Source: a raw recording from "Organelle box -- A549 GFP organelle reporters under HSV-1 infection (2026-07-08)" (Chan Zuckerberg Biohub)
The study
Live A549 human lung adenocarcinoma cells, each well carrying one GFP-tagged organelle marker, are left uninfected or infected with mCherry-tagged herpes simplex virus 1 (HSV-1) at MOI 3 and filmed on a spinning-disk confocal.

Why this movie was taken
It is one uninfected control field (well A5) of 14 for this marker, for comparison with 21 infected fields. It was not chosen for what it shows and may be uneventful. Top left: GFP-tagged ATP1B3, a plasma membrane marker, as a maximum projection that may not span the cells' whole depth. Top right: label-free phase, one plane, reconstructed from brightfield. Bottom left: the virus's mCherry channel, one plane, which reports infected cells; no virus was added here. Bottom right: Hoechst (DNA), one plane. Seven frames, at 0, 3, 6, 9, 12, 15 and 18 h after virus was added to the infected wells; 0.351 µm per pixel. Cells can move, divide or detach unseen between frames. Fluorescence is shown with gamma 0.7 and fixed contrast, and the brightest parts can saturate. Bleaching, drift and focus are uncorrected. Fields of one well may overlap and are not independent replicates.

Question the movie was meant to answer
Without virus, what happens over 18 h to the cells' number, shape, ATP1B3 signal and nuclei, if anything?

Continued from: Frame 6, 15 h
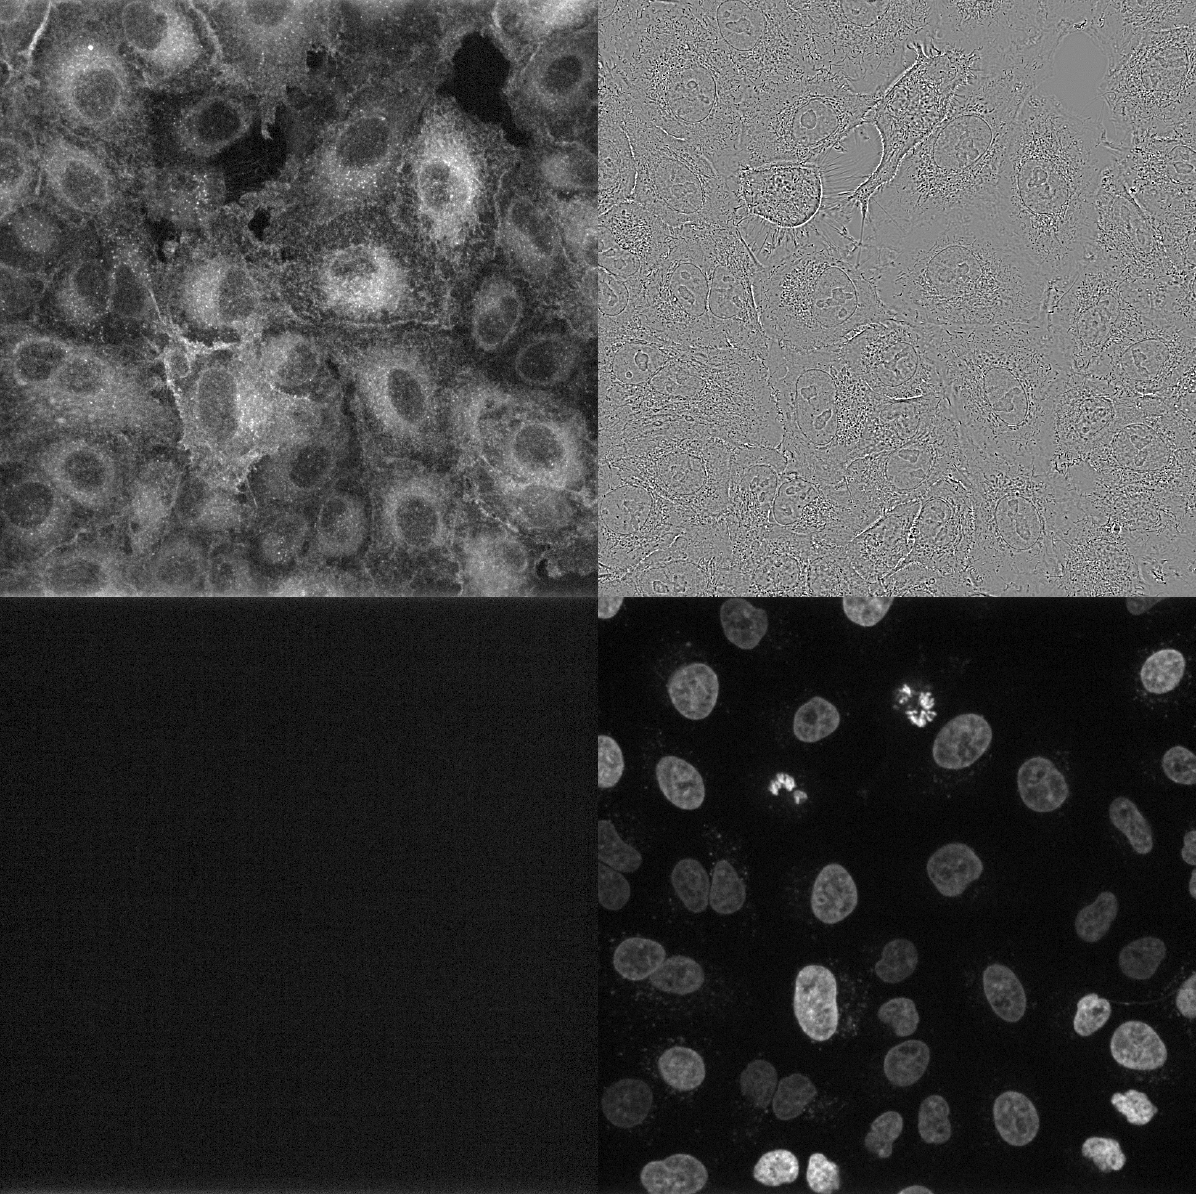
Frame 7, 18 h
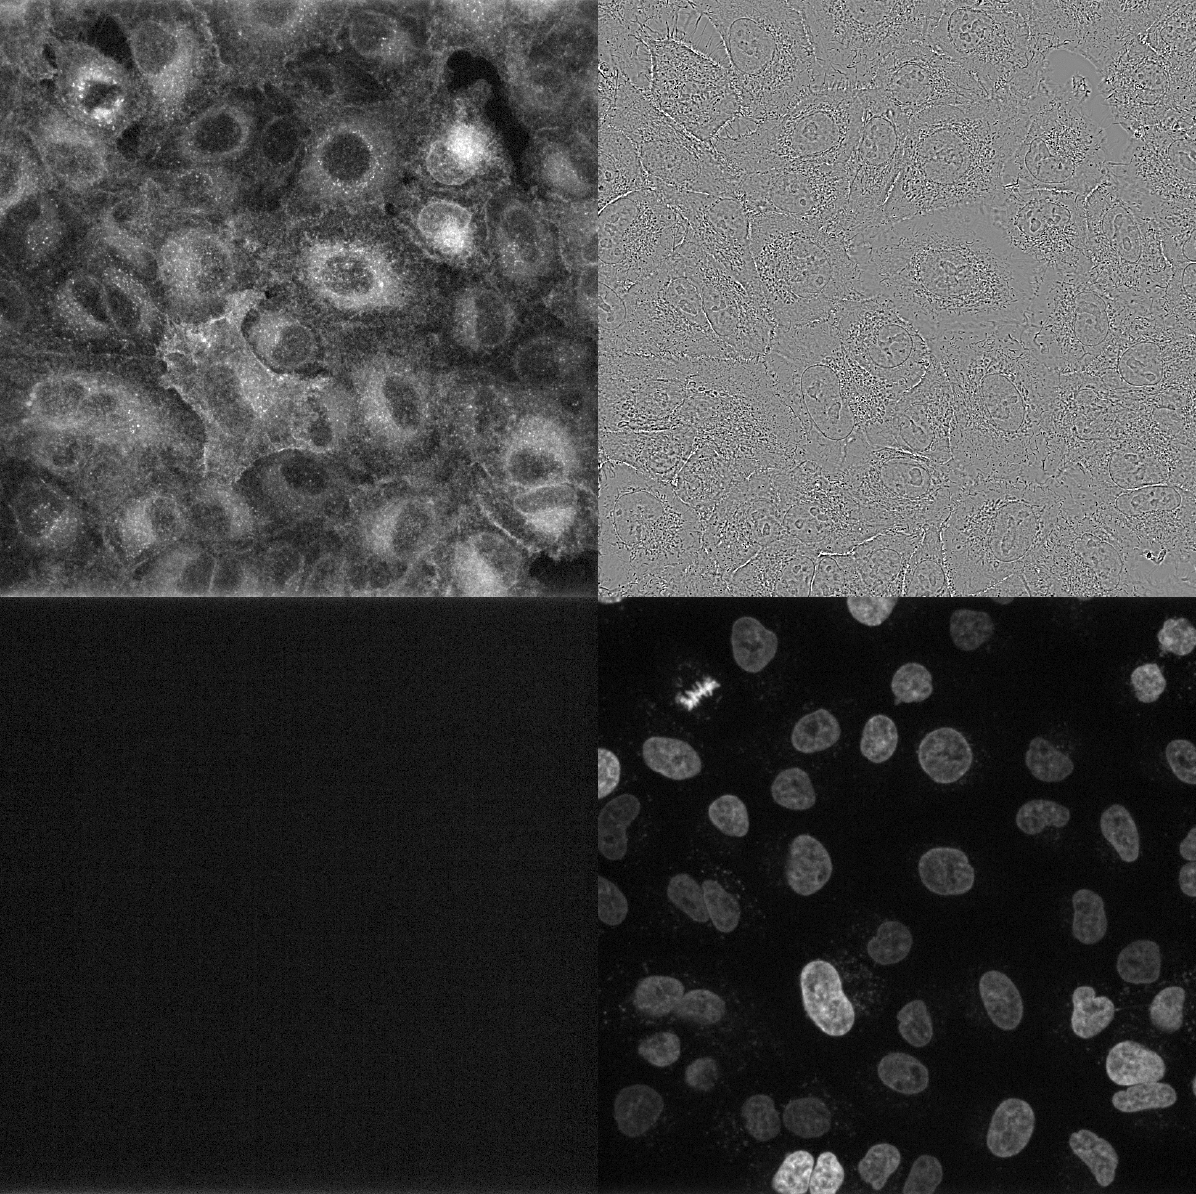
Both mitoses seen at 15 h finished: each prometaphase cluster has given way to two small, smooth nuclei, and the daughters have respread, closing the gap between them. The remnant of the large upper hole persists only as a narrow crescent of about 300 µm². The nearby ATP1B3-rich cell has probably divided too. Two equally bright cells replace it, each with a compact ATP1B3 pool on the side of its nucleus away from its sister, plausibly a Golgi-rich region still reflecting the spindle poles.

Small pairs replace single nuclei at the upper right and lower left, and one upper-left cell has chromosomes on a metaphase-like plate, flanked by ATP1B3-rich membrane, with a small new gap beside it. The count reaches about 52, so division continues despite crowding.

The scalloped cell drew in beside a neighbour it had overlapped, leaving concave edges. The nucleus at the far end of the chromatin thread has come nearer, and a fainter, shorter strand of about 13 µm still appears to join the pair, so the bridge probably remains unbroken. Over 18 h, uninfected cells migrated, divided and nearly closed the sheet, leaving about 1% uncovered, with ATP1B3 remaining marginal and perinuclear, no clear death and no mCherry.

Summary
A549 cells fill open substrate by migrating, spreading and dividing, while ATP1B3, a Na⁺/K⁺-ATPase subunit, marks their margins and internal membranes. At 0 h about 33 nuclei lay in a patchy layer of spread or narrow cells, some with long fingers. From 0 to 6 h the cells broadened, crawled and changed neighbours, cutting the uncovered area from about 28% to 12% of the field with little change in nuclear number, so movement did most of the closing. At 9 h a cell body had probably followed its leading arm into the largest gap, and a new close pair of nuclei hinted at an unseen division.

Division became clear at 12 h, when close pairs of small nuclei replaced single ones. At 15 h two cells were probably in prometaphase, one rounded and one narrow, and their withdrawal briefly reopened space. By 18 h both had yielded respread daughters, another cell was in metaphase, and about 52 nuclei occupied a sheet with only about 1% open. Crowding had therefore not stopped proliferation. ATP1B3 probably reflects both surface pump and a secretory pool, although the projection overlays the two.

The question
The movie answers the question partly. Without virus, nuclei in the field rose from about 33 at 0 h to about 52 at 18 h. The 12, 15 and 18 h frames support division as a contributor, but edge crossing also affects the count. Cells changed from separated, partly narrow shapes to broad, contacting ones, with temporary contraction at mitosis. Nuclei stayed mostly oval, apart from mitotic, newly divided and lobulated ones. ATP1B3 remained perinuclear and marginal, with fewer prominent fingers and persistent differences between cells. Its mean signal over covered area fell by roughly a quarter, and by a fifth in an uninfected field of another well, but bleaching, focus and cell flattening could explain this, so no change in pump amount can be inferred. No death was clear, but cells could detach between frames. mCherry stayed at background throughout, whereas it rose strongly in an infected field.

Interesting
1. Hoechst strands join two lobulated nuclei from 3 h, stretch into a thread by 6 h and last clearly to 15 h; a faint, shorter strand probably remains at 18 h. This is probably a chromatin bridge left by a faulty division shortly before filming. It may pull on the nuclei, as bridges do in other human cells [PMC12528419]. Frequent z-stacks with tagged histone and lamin, plus DNA-damage markers, would test this.

2. Faint Hoechst puncta surround some nuclei in every frame, and about three times as many are detected at 18 h as at 0 h; a field from another uninfected well shows a similar rise. They could be mitochondrial DNA, dye in lysosomes, debris or mycoplasma. Their presence is fairly certain, their identity is not. TFAM and LAMP1 co-labelling and mycoplasma PCR would separate these possibilities.

3. At 18 h, two probable sisters carry compact ATP1B3 pools on opposite outer sides, and ATP1B3 flanks the metaphase plate in another cell. Membranes may follow the spindle poles through division, the daughters' pools plausibly being Golgi. Confidence is moderate for the pattern and low for the cause, since folded surface membrane could look alike. Live Golgi, ER and centrosome markers with z-stacks every few minutes would test it.

